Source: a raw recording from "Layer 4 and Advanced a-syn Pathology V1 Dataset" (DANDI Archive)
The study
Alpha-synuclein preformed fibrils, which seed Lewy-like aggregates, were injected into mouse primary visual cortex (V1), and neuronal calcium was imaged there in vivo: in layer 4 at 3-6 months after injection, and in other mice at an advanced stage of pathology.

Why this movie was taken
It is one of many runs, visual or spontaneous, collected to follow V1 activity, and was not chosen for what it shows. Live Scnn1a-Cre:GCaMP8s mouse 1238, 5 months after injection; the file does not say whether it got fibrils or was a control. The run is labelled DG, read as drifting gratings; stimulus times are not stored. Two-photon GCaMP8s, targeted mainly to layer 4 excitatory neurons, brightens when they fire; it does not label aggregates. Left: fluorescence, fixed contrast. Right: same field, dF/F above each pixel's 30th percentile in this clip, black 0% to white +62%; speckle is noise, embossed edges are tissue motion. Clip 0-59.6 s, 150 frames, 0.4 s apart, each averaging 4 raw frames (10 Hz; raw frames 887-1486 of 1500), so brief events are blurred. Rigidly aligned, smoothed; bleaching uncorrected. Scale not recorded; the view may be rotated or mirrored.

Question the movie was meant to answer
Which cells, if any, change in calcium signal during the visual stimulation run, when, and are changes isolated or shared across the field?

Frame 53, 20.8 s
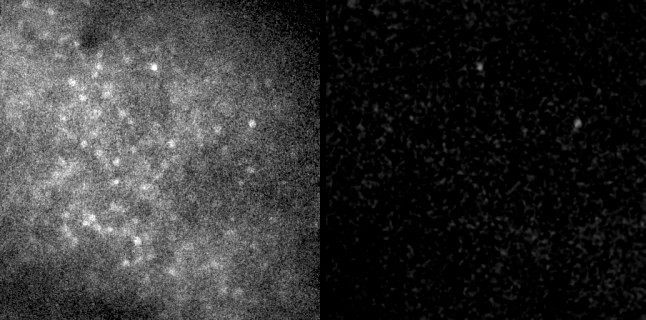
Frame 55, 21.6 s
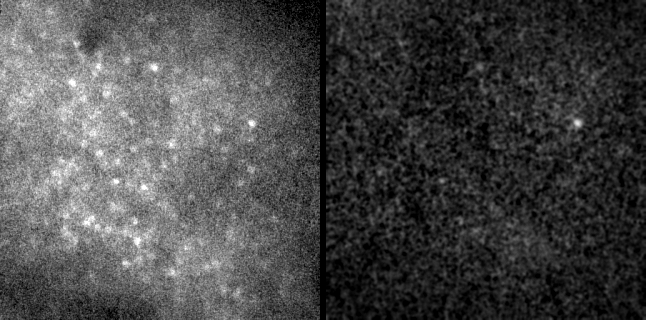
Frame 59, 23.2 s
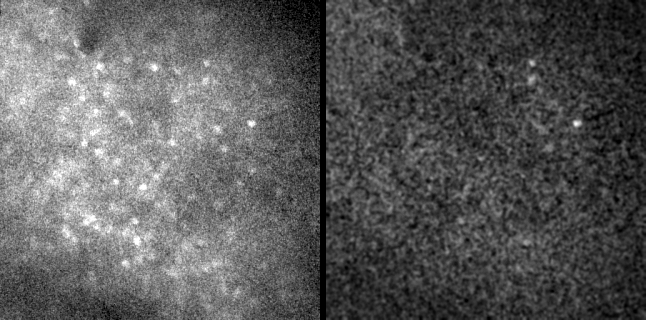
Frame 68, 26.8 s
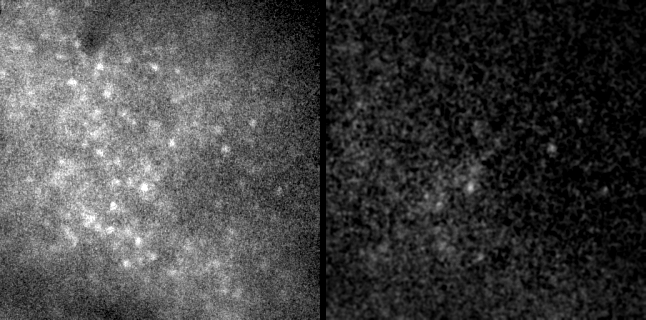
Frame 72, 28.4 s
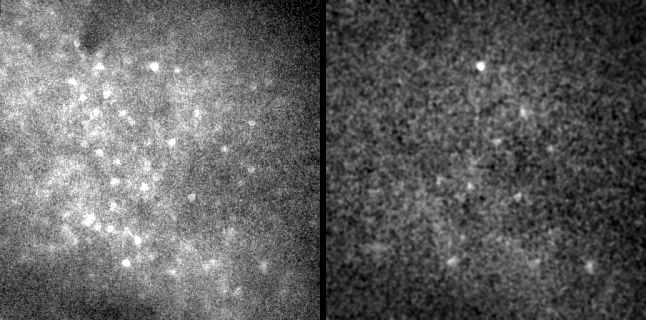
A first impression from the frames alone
Several soma events fall near one phase of the 4.0 s rhythm, just before its trough. Frames: peaks or clear appearances fall near 20.4 s (upper, far-right and central somata), 28.4 s (upper, central and others), 40.4 s (central and right-hand somata), 44.0-44.8 s (central soma) and 55.6-56.0 s (a separated pair). These are close to multiples of 4.0 s. Shared lows follow or accompany them at about 20.8, 28.8-29.6, 40.8, 44.0-45.2 and 56.0 s. The summary reports a 4.0 s rhythm in the diffuse signal but does not link soma timing to it. Inference: somatic spiking may be paced by the grating cycle with a later phase than the neuropil, or followed by network suppression. Events at 10.0, 25.6, 31.2, 34.0, 47.6 and 58.8 s do not fit well, so selection of examples is a real risk.

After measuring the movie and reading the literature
Cell flashes not shown to follow grating rhythm
In a mouse probably watching repeating visual patterns, the imaged patch of brain brightens and dims every 4 seconds, but flashes of single nerve cells are not shown to trail that rhythm: a weak hint in this movie does not repeat in three other such movies.

The tests this claim most needs, event phases over the full run against true stimulus times, cannot be run. Those that can be run do not support it: the claimed late soma phase repeats in 0 of 3 other grating runs.

The examples are real. At 20.4, 28.4, 40.4, 44.0-44.8 and 55.6 s compact sources rise 0.2-0.4 dF/F above their surround. The field rhythm is also real: an isolated 0.25 Hz line, 3.7% amplitude, steady between halves. Multiples of 4 s fall between its peak and trough.

The link is weak. Counting every clear maximum of six named sources, phases are indistinguishable from uniform (29 maxima, p=0.45). Across 67 events in 44 cells R=0.185, p=0.17; shifting whole cycles gives p=0.078. One result favours the reader: a test aimed at exact multiples of 4 s gives p=0.016-0.022. That phase was picked from this clip, was one of five delays tried, and fades 0.4 s later. It fails in the same mouse's second grating run and in two other mice. The soma-field delay here, 0.55 s, has an interval including zero. Power is low: 20 added locked events were detected in only 27 of 60 draws, so weak locking remains possible.

In two of four grating runs somata lead the field, by 0.8-0.9 s, opposite to the proposal. Only mouse 1271 clusters under every setting, and its off-soma sham regions partly share that locking.

The field line appears in all four grating runs, with peaks within about 0.7 s of each other counted from run start. I infer a visual schedule started with acquisition; the cause is untested. Against this, mouse 1304's spontaneous run has a weak 4 s component at a similar phase (p=0.043), and 1303 and 1304 have some 0.25 Hz horizontal motion. In the main run, brightness scaling and the weak correlation with lateral shifts argue against light or lateral motion; axial motion is not excluded.

Suppression after soma events needs no rhythm: the field returns to average, not below, and the spontaneous run of the same mouse looks similar.

Averaging and the 15-cycle excerpt cannot create the line, though excerpting could create the weak directed result. Neuropil answering gratings more reliably than somata is published for layer 2/3 (PMC5519560). Only an unproven layer 4 phase offset would be new. No source paper was found, and treatment is unrecorded, so nothing here bears on alpha-synuclein.

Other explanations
1. Somata weakly locked, in phase with or before the field (about 25%). For: in 1271, 247 events, R=0.198, p=0.0005, per-cycle 0.005, soma leads field by 0.91 s (interval 0.59-1.21); 1238 DG054 leads by 0.83 s (0.16-1.53). Against: 1238 DG054's undirected p is 0.11; its interval is a bootstrap over cells only; off-soma sham ROIs in 1271 also lock under light subtraction (R=0.57) and, in small numbers, under stronger subtraction.
2. Somata paced later than neuropil (about 6%). For: the directed result above. Against: 0 of 4 grating runs has a delay interval above zero, and 2 of 4 lie below it.
3. Suppression after soma events, specific to the rhythm (under 4%). For: main-run field is high 0.4 s before events (z=4.9), average 0.4 s after (-0.4). Against: it is not lower than average, and the same mouse's spontaneous run is similar (z=3.9 and 1.7). Subtraction may itself place residual peaks on the falling phase (inference).
4. Motion, focus or light making the field line (under 15%). Against, in the main run: shifts correlate with field 0.08-0.11, axis lines 2.2 and 0.2 times neighbours; amplitude scales with brightness (r=0.93, intercept -1 of 17 counts), unlike additive light. For: horizontal shift has a 0.25 Hz line 4.9 times neighbours in 1303 DG and in 1304 spontaneous; sharpness correlates -0.90 with the field and has a line 7.9 times neighbours. Brightness normalisation predicts the last, but axial motion is not excluded.

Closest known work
Nearest: PMC5519560 (opened in passages), neuropil in mouse V1 layer 2/3 responds to moving gratings more strongly and reliably than nearby somata. Same: clear field locking, weak soma locking. Differs: layer 2/3, OGB/GCaMP6s, 0.5-0.6 s gratings with known times, no fibrils. Left as new: only an unproven soma-field phase offset in layer 4.
PMC6971207 (opened in passages): layer 4 somata and neuropil change oppositely with stimulus familiarity. Same: layer 4, Scnn1a-Cre for endoscopy. Differs: phase-reversing gratings, GCaMP6f, learning.
PMC7092962 (opened in passages): about 90% of layer 4 cells respond to gratings, so locking is expected. 
PMC8643497 (opened in passages): striatal fibrils, somatosensory layer 2/3 hyperactivity and synchrony; no gratings.
PMC11291145 (search result only): cortical hyperexcitability after fibrils.

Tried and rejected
CANNOT BE RUN: full 1,500-frame runs (600 given), true stimulus phase, per-orientation averages, treatment comparison. Not done: spike deconvolution.
RUN: fitted, full and 0.7 surround subtraction, peaks and onsets, sham ROIs; amplitude cuts and per-cycle shifts; other periods; motion, sharpness, brightness scaling, event-triggered field; directed delays, bootstrap, halves, repeated power draws.
RESULTS THAT MOVED WITH SETTINGS: main p_shift 0.10-0.34; 1238 DG054 0.002-0.11; 1303 DG 0.000-0.60; 1304 spontaneous 0.034-0.70, two of six below 0.05. Light subtraction lets the shared signal leak in. Directed delays also gave p=0.018/0.056 for 1238 DG054 at 0.8 s before the peak and 0.022/0.106 for 1303 at the peak. No correction for multiple tests was made. ROIs were automatic and not checked singly.
PROCESSING: averaging four frames blurs times by about 0.2 s and cannot by itself make a 4 s line; the clip holds exactly 15 cycles, so 0.25 Hz falls on a spectral bin, which sharpens but does not create it. Measurements used the fluorescence panel with gamma undone, not the dF/F panel; 0.1% of pixels were at white and 1% at black. The dF/F display does let field-wide highs inflate apparent soma events, as at 28.4 s. Excerpting could produce or hide the weak directed result.

